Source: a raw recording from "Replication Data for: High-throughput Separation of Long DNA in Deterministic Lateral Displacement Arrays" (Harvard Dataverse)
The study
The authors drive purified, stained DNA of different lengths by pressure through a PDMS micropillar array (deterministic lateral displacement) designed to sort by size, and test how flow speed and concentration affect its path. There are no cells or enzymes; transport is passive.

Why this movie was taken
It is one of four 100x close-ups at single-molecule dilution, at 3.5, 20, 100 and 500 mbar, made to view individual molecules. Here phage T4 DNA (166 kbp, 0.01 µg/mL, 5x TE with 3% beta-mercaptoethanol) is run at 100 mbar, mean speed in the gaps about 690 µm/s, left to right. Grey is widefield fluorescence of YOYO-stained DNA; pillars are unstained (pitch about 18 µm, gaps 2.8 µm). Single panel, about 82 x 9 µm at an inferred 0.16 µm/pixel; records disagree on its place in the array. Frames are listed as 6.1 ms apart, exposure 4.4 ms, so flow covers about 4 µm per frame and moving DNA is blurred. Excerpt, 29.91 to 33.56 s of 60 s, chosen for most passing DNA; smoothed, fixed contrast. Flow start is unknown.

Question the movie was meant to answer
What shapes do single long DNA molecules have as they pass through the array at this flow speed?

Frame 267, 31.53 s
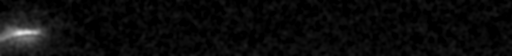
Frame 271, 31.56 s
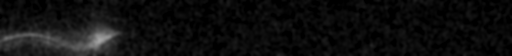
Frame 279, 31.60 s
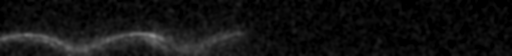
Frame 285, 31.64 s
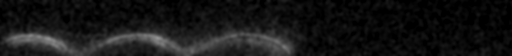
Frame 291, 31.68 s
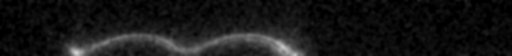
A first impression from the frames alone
DNA seems to change lanes between pillars: each piece slows pore by pore, then leaves sideways, and the long T4 thread does it too. Seen in the frames: the second long thread advances at roughly 570 µm/s, then 220, then about 50, and leaves over the lower edge (31.53-31.88 s). The third signal goes from about 340 to 220 to 110 µm/s and leaves the same way one pore further on (32.9-33.2 s). The doublet goes from about 510 to 250 to 90 µm/s and leaves at nearly that place (33.14-33.36 s). Another piece comes in over the upper edge at about 33.27 s, as if arriving from the next lane up. Established knowledge: in deterministic lateral displacement, objects that act as small follow the flow and periodically slip between two successive pillars of a row (zigzag mode), while large ones are bumped and stay in lane. The stream that slips through passes close to the stagnation zones of the pillars. Inference: the slowing and sideways exits are individual zigzag steps. If so, a thread of nearly genome-length brightness behaved like a small particle, while the first thread crossed about 80 µm without leaving the strip. Stretched T4 may therefore have no single effective size, and its route may depend on where it enters and how it is folded. The summary's slow pocket describes part of this but does not connect it to sorting.

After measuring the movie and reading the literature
DNA slips between pillars, perhaps changing lanes
In one movie at a medium-fast flow, three pieces of DNA, including one of the two long threads seen, slowed over a few pillars, slipped sideways between two neighbouring pillars and did not come back into view in their lane, although the lane they would have entered lies outside the picture.

What could not be tested comes first. The lane beyond the strip is out of view, there are no tracer beads, and the flow direction relative to the camera is unmeasured. Lane change is therefore inferred, and its cause is untested.

What is seen is solid. Pillars show as shadows, and DNA leaves the strip in the openings between successive pillars. The second long thread's tip slows from about 510 to 40 um/s, stops near x 305-319, and the thread reels in and disappears over the lower edge by about frame 341. A third signal and a doublet do likewise. In 3 of 3 testable exits, the lane downstream stays at or close to background while watched (about 0.1-0.2 s), whereas the same measure detects molecules that do come back. A fourth, faint exit cannot be tested. Two entries from the upper edge are clean, with a dark lane upstream; three more are ambiguous. All five best-tested events go downward.

That is the expected side. Pillar rows rise to the right in all four movies, and at 20 mbar the DNA rides on the lower row, as objects bumped by it should. The doublet sinks pore by pore before leaving. These are the marks of a zigzag step.

Results against it: the last piece touched the upper edge and came back, so reaching an edge is no proof. At 500 mbar the DNA rides the upper side, which simple bumping does not predict. Three exits in about 36 column passages is not convincingly above a tracer's rate, and none in about 95 at 20 mbar is only weakly below it. The row slope exceeds the nominal one, so the camera is tilted. Locally tilted flow near the array side remains possible.

Other movies: entries of the same direction at 500 mbar; none in about 42 tracks at 3.5 and 20 mbar. This fits the paper's outlet data, full displacement to 160 um/s and partial above, but each pressure is one recording.

Processing: the exits are visible in single frames, so projection or averaging did not make them; projections served only to place pillars. I found no repeated or paired frames, which does not match the note that only half are distinct; if timing is wrong, speeds change but not the slowing. The excerpt was chosen for most passing DNA, so frequencies are not representative. The narrow strip could hide later returns.

Not established: no single effective size, or routing by entry point or folding. One long thread crossed, one did not. The nearest paper opened is the source, PMC9611613; what is new is only the single-molecule event behind its partial displacement.

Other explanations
1. Dip into the opening and later return to the same lane: about 15%. For: the last piece did so at the upper edge; DNA at 20 mbar dips about 20 px below the crests and stays. Against: 3 of 3 testable exits show no return, but the doublet's watch is only about 0.11-0.2 s, and thread 2 and the third signal were followed for about 30 frames (0.18 s).
2. Locally tilted flow near a side wall or array end: about 25% (also a lane change, but not about size). For: the paper puts the view at the displaced outlet side; 3 clear exits in about 36 column passages is above a tracer's 1/50-1/33, but not convincingly (hand-calculated binomial P about 0.035 and 0.095; with the faint exit 0.006-0.023). Against: 20 mbar openings stay empty, though possibly elsewhere.
3. Fragments behaving as small particles. Likely enough for the third signal and doublet, about 5 and 24 times dimmer than thread 2; does not explain thread 2.
4. Sticking to a pillar: about 3%. Thread 2's tip creeps on, the thread reels through and the site clears.
5. Imaging artefact: under 2%. See full report on excerpting.

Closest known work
Nearest opened: PMC9611613, the source. Same device and movies; reports partial displacement as an ensemble outcome and zigzag of DNA from others' work. Left as new: seeing single molecules, one of them a long thread, leave through an opening, with the direction and pore-by-pore approach.
PMC13118485 (opened, passages): probabilistic routing between zigzag and displacement for microspheres and clusters, with diffusion, non-integer period and boundary effects as causes. Same idea of mixed routing; beads and outlet counts, no DNA.
Chen et al. (reference 13 of the source; not opened): stretched T4 zigzags in another array, as cited by the source.
PMC5827740 (abstract only): flow rate and viscoelastic fluid shift the critical size for particles; not single DNA.
PMC10603618, PMC10893274 (abstracts only): waves in concentrated DNA; not dilute molecules.
Only openly licensed papers were searchable.

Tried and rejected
Non-return and upstream-dark tests cut my first count from 4 exits and 4-5 entries to 3 clear exits and 2 clear entries; the faint exit and three entries stay untested or ambiguous. The claim that crossings exceed a tracer's rate is withdrawn: with 3 exits P is about 0.035-0.095 (hand-calculated). 100 against 20 mbar with 3 of 36 against 0 of 95 gives a hand-calculated Fisher P of about 0.02; passages of one molecule are not independent, denominators are estimates, so indicative only. Zero in 95 would occur 5-15% of the time for a tracer, so the 20 mbar absence does not prove bumping. Openings at 3.5 and 20 mbar are marginally above control at some sites (15-16 against 10-12; up to 28 against 12-23), read as flare but not proved. The streaks along opening columns suggest 0.2-0.35 s in or near the opening; a molecule sitting in the pocket could give them too.

